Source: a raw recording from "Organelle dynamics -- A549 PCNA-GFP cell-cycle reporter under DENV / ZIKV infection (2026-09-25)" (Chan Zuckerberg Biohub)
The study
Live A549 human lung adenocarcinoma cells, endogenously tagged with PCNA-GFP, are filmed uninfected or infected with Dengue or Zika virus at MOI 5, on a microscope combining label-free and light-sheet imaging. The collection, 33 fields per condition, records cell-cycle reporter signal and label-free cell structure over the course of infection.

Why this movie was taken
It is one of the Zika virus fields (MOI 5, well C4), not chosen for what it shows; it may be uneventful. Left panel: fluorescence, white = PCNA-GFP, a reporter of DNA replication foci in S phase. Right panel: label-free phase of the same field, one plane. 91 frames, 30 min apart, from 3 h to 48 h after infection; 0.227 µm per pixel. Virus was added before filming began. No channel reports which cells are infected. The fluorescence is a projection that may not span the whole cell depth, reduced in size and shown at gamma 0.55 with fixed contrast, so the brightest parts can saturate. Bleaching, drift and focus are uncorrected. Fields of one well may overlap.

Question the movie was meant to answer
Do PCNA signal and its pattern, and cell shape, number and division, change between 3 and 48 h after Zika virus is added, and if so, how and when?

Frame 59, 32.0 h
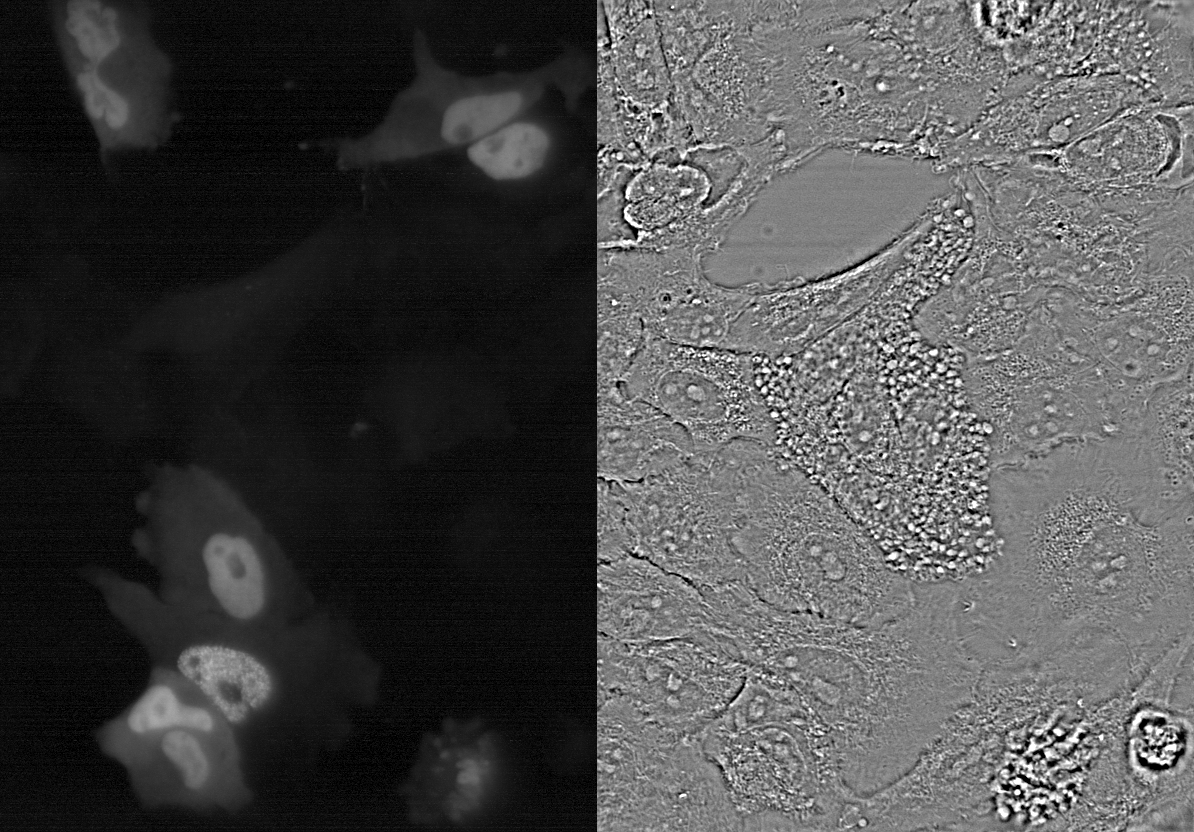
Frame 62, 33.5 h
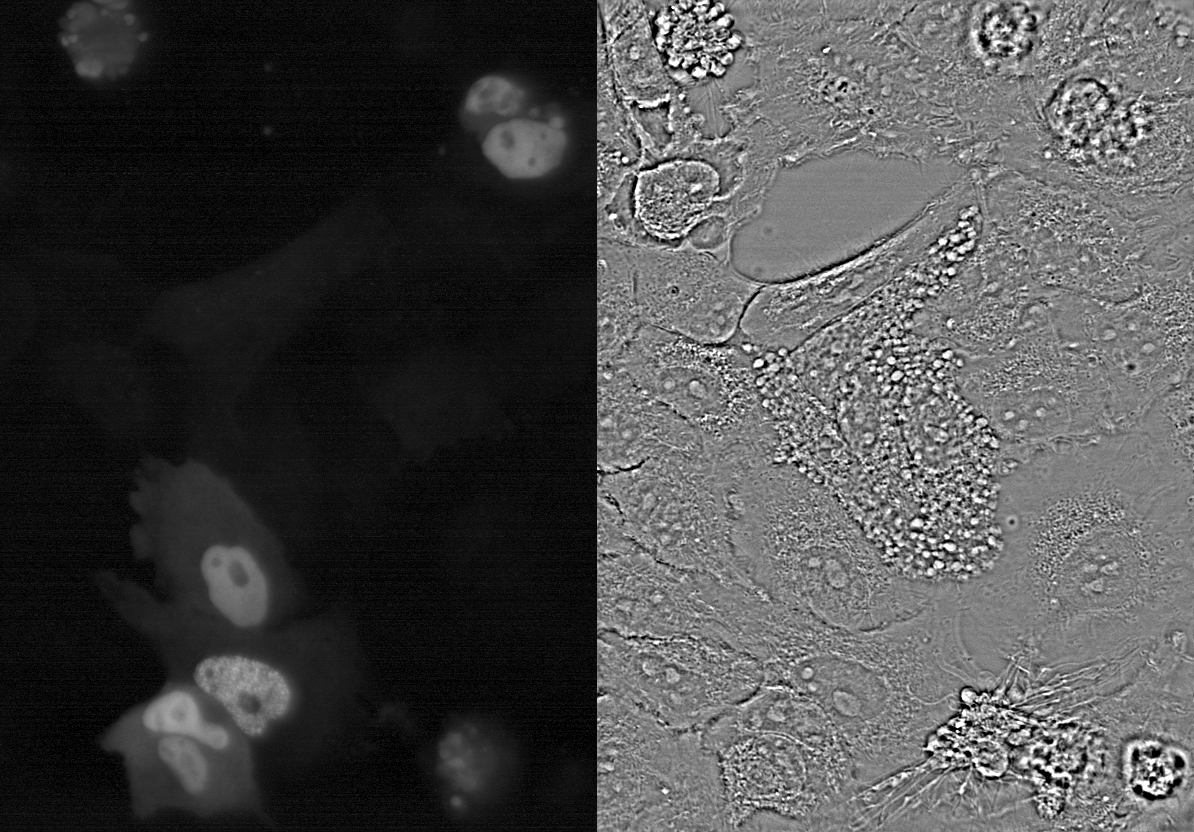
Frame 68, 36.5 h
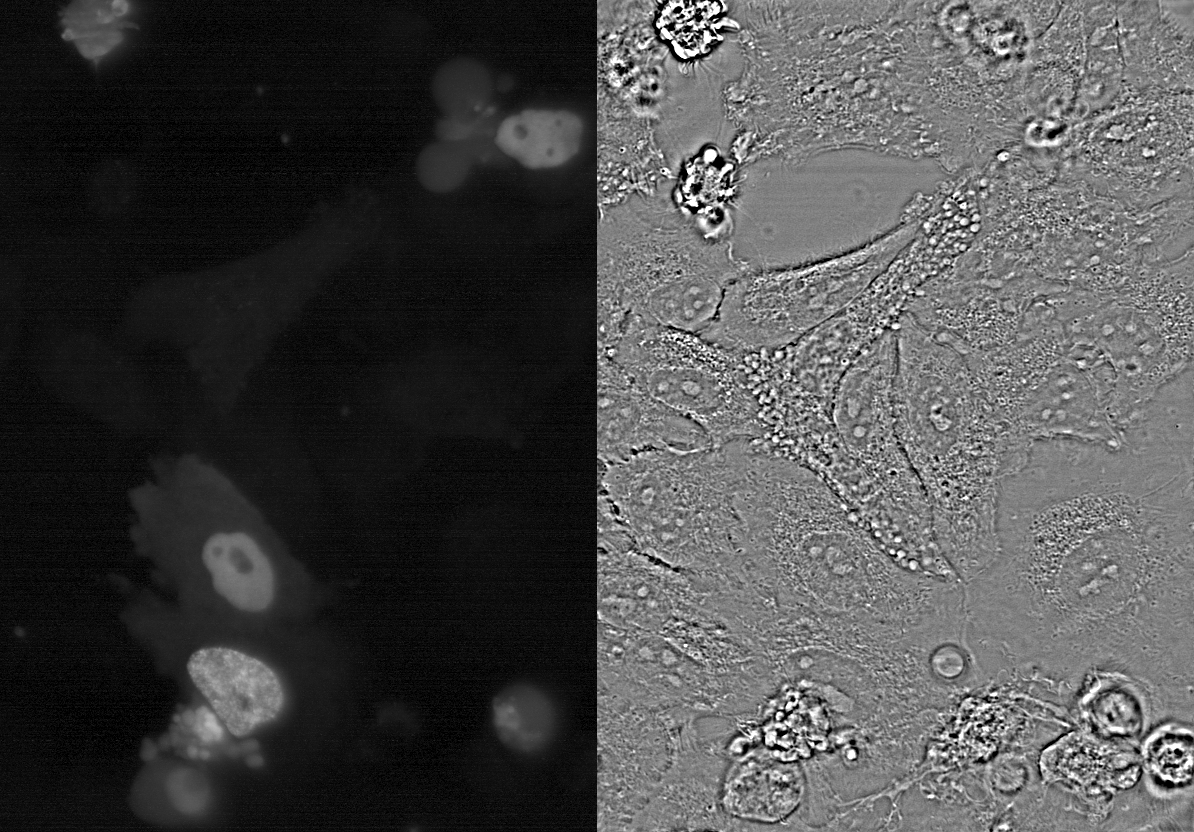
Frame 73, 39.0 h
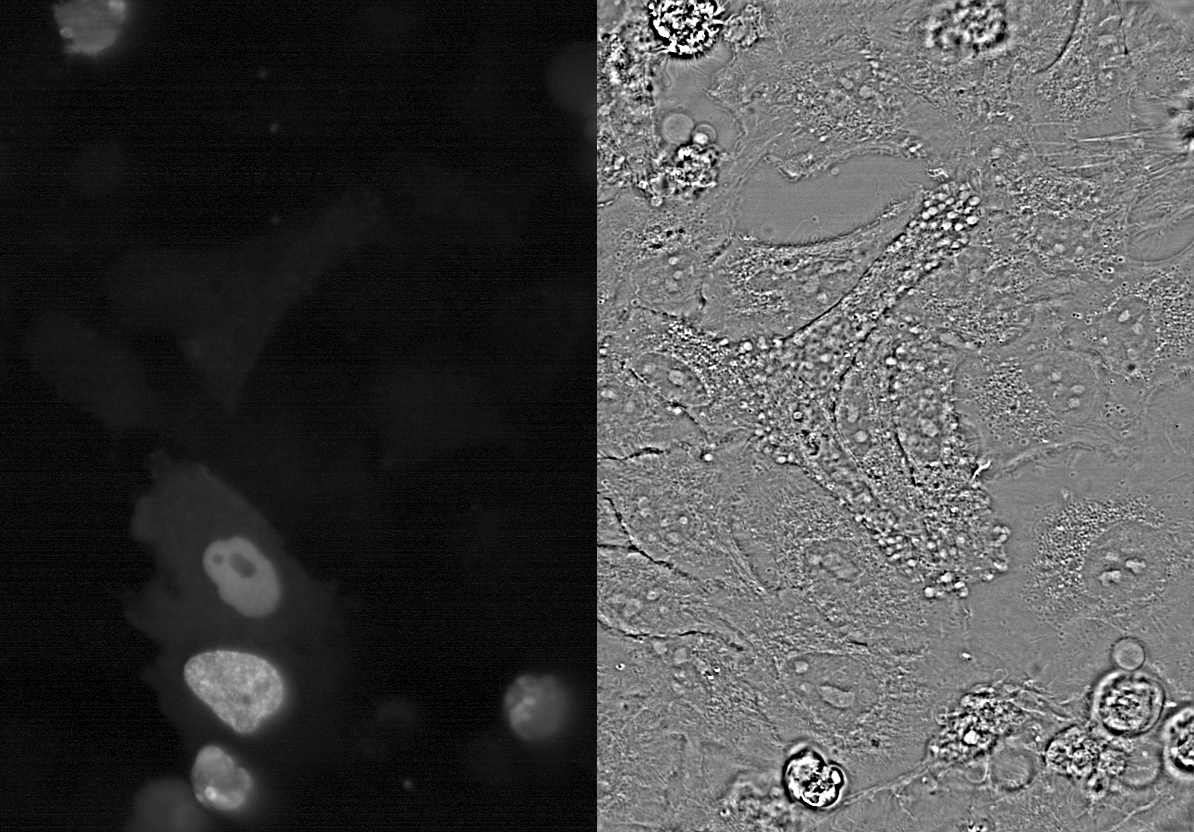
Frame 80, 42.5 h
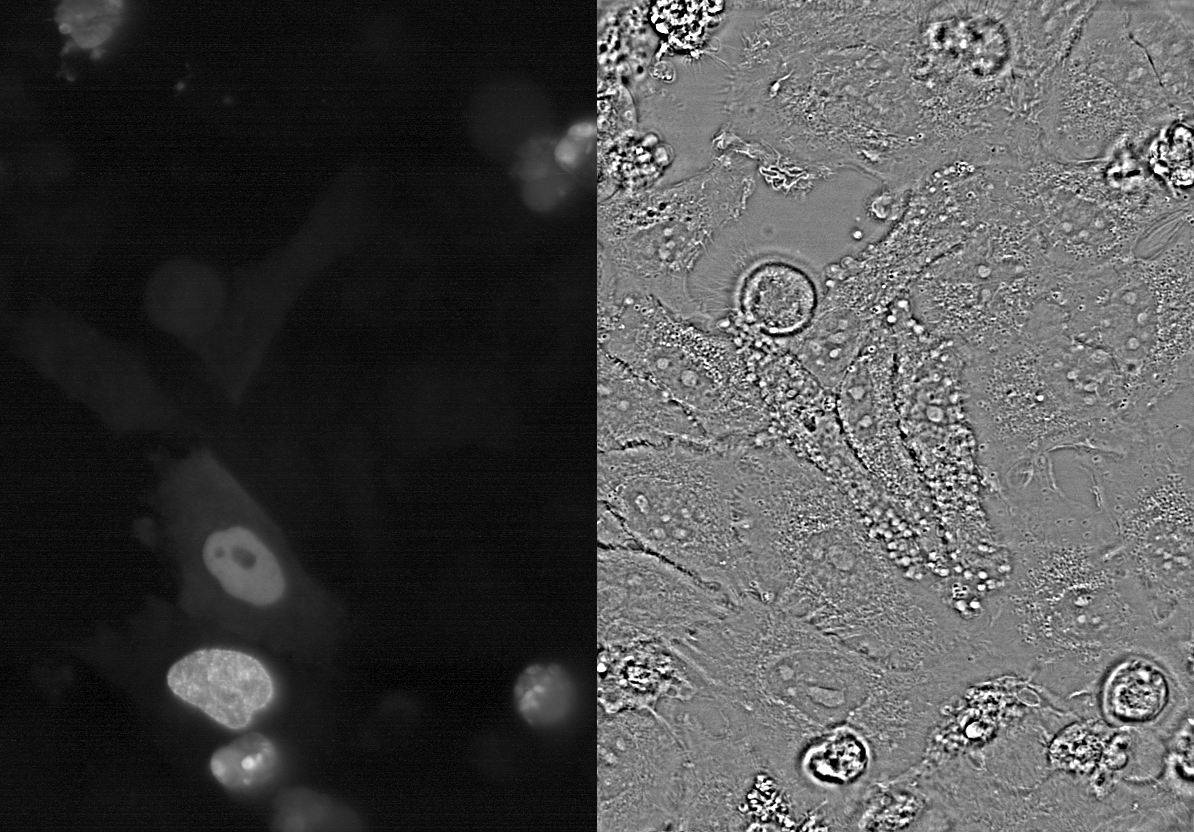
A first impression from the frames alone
One S phase starts normally, builds a peripheral PCNA rim, then stalls without late clusters. Seen: PCNA gathers into foci by 30.0 h, becomes finer, lines the nuclear edge from about 42 h and still does so at 48 h. The nucleus enlarges, and the notes put its total PCNA at about three times the start, level after about 45 h. Foci last at least 18 h, against 13.5 to 15 h in the uninfected S phases quoted in the notes. Known: late S phase usually shows few, coarse PCNA clusters, and these do not appear here. Inference: origin firing succeeds but mid-to-late replication slows, through nucleotide shortage, checkpoint signalling, or interferon or viral stress in this cell or from dying neighbours. It is one cell.

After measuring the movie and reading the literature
DNA copying stays midway in one Zika-field cell
In a Zika-exposed culture one cell began copying its DNA normally but still showed a middle-stage pattern 18.5 hours later, longer than the 11.5 to 16 hours timed in six uninfected cells; 3 of 13 copying cells counted in four Zika fields behaved this way and 8 finished, too few to blame the virus.

PCNA, the clamp that holds DNA polymerase on its template, reports S phase by pattern: many small foci, then nucleolar and peripheral sites, then, in these cells, coarse late clusters. Does one nucleus in a Zika field begin this programme and fail to finish it?

What cannot be tested comes first. No channel shows infection, DNA synthesis or damage signalling, and the raw stack is unavailable, so the cause is open.

The nucleus begins normally. After at least 26 h smooth, foci appear at 29.5-30 h. They become finer, the PCNA gap over the nucleolus fills while the nucleolus persists in phase, and a rim appears from about 36-38 h. The pattern remains at 48 h, 18.5 h after onset. Total PCNA rises 3.4-fold and is nearly level in the last 3-4 h.

Six closely timed uninfected S phases lasted about 11.5-16 h. They too show a rim in mid S, so the rim is ordinary. In the three measured, granularity then climbs to about 0.30 at 12-15 h and collapses as S ends; the target never exceeds 0.114 after 6 h and sinks to 0.076, near its pre-S value. Two cautions: its foci were already weaker than control in mid S, and some 0395 control nuclei are still fine at about 12-15 h when the film ends. Saturation and bleaching do not explain the result, and sharp edges argue against defocus. Projection and downsizing could hide some clusters, although they do not in neighbours filmed the same way.

Across four Zika fields I counted 13 S-phase nuclei: 3 over-long without a clear coarse stage (main; one in 0257, which dies; one in 0330, whose foci dissolve), 8 that finished, and 2 that died in S too early to judge. Three of 11 against 0 of 6 is not significant (p about 0.24), and all Zika fields share one well. The 0257 nucleus also coarsened slightly.

So an abnormal mid-to-late S delay is well supported in this cell, and two others resemble it; a full stall, and a viral cause, are inferences. A stretched S phase with late clusters after 48 h remains possible.

The record reports nothing on this. The nearest paper opened shows hydroxyurea prolonging S and removing late PCNA patterns (PMC3447815); stress-response fork slowing is a possible route (PMC7366693). Hammack 2019 on Zika could not be opened. Scoring coarse-stage passage in all 99 fields, with EdU, γH2AX and viral antigen, would decide it.

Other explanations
1. Slow but otherwise normal S phase (about 1.5x), late clusters after filming: 0.3 for the target. For: nucleolar filling and rim maximum come late (about 10 and 16 h against about 7-8 and 10-12 h); censored at 18.5 h; total PCNA rose until about 45 h. Against: granularity falls where controls climb from 8-9 h; the 0330 nucleus, measured to 28 h after onset, never became coarse.
2. Spontaneous replication stress or a slow, senescing cell unrelated to virus: 0.3. For: at least 26 h smooth beforehand; 3 of 11 against 0 of 6 is not significant. Against: none among six closely timed controls. Tetraploidy gets no support: area about 6,000 px lies in the control range 4,900-7,300.
3. Bystander effect (interferon, dying neighbours) rather than infection of this cell: not separable. The cell stays flat and non-vacuolated while neighbours die.
4. Projection: 0.1. It may omit part of the depth, sums or blends planes, and the picture was reduced in size, all of which lower granularity and could hide late clusters. The target's weaker contrast throughout fits this partly. Against: coarse clusters are visible through the same pipeline in both wells, and rim and edge stay sharp. The raw stack could not be checked. The half-hour sampling could not miss a coarse stage, which lasts several frames in controls.
5. Repair-type PCNA foci in the last hours: 0.1. Onset and early progression match S phase.

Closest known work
NEAREST OPENED: PMC3447815, live endogenous PCNA chromobody in HeLa. Low-dose hydroxyurea doubles S phase (16-20 h against about 8 h) and abolishes the synchronous mid and late PCNA patterns. Same: prolonged S with small foci and a missing late stage. Differs: drug; early-S-like pattern without peripheral accumulation; no virus. Left as new: a persistent mid-S rim pattern in 3 nuclei of Zika fields, cause unknown.

PMC7366693 (opened): the integrated stress response, including the PKR activator BEPP, slows forks and DNA synthesis through histone shortage. A possible mechanism, untested here.

PMC10653888 (abstract): Dengue and Zika raise eIF2alpha phosphorylation through PKR, peaking at 24 h; translation arrest with DENV4 only, which weakens the histone-shortage route for Zika.

PMC9093132 (opened): Zika in human neural progenitors; DNA damage and mitotic catastrophe without ATM, ATR or Chk1 activation above mock. Different cells, no live S-phase readout in the passages read.

Hammack 2019, PMC6798117 (tried, not openable; title seen): Zika DNA-damage response in neural progenitors. From memory it also reports S-phase arrest; unverified, and it may cover much of this.

PMC9469085 (abstract): Neospora-driven S-phase arrest with PCNA sub-phases.

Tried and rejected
Two automatic segmentations merged or cut nuclei and were discarded; a star-shaped edge tracer worked, except that it cut the target at frame 55 in a check. Mean rim/interior ratio was uninformative (about 1), replaced by local rim contrast. 'A rim is abnormal' was rejected: uninfected nuclei show it in mid S. Rim start at 42 h corrected to about 36-38 h. 'Zika cells generally stall' was rejected: 8 of 13 finished. Two Zika-field nuclei that died in S (0232, 0257) were not counted as stalls. 'No control resembles it' was narrowed: 0395 nuclei are unfinished and fine at about 12-15 h when filming ends. Not run: frame-by-frame timing of the remaining control S phases, and the Dengue movie (calls and movie limit were used up).

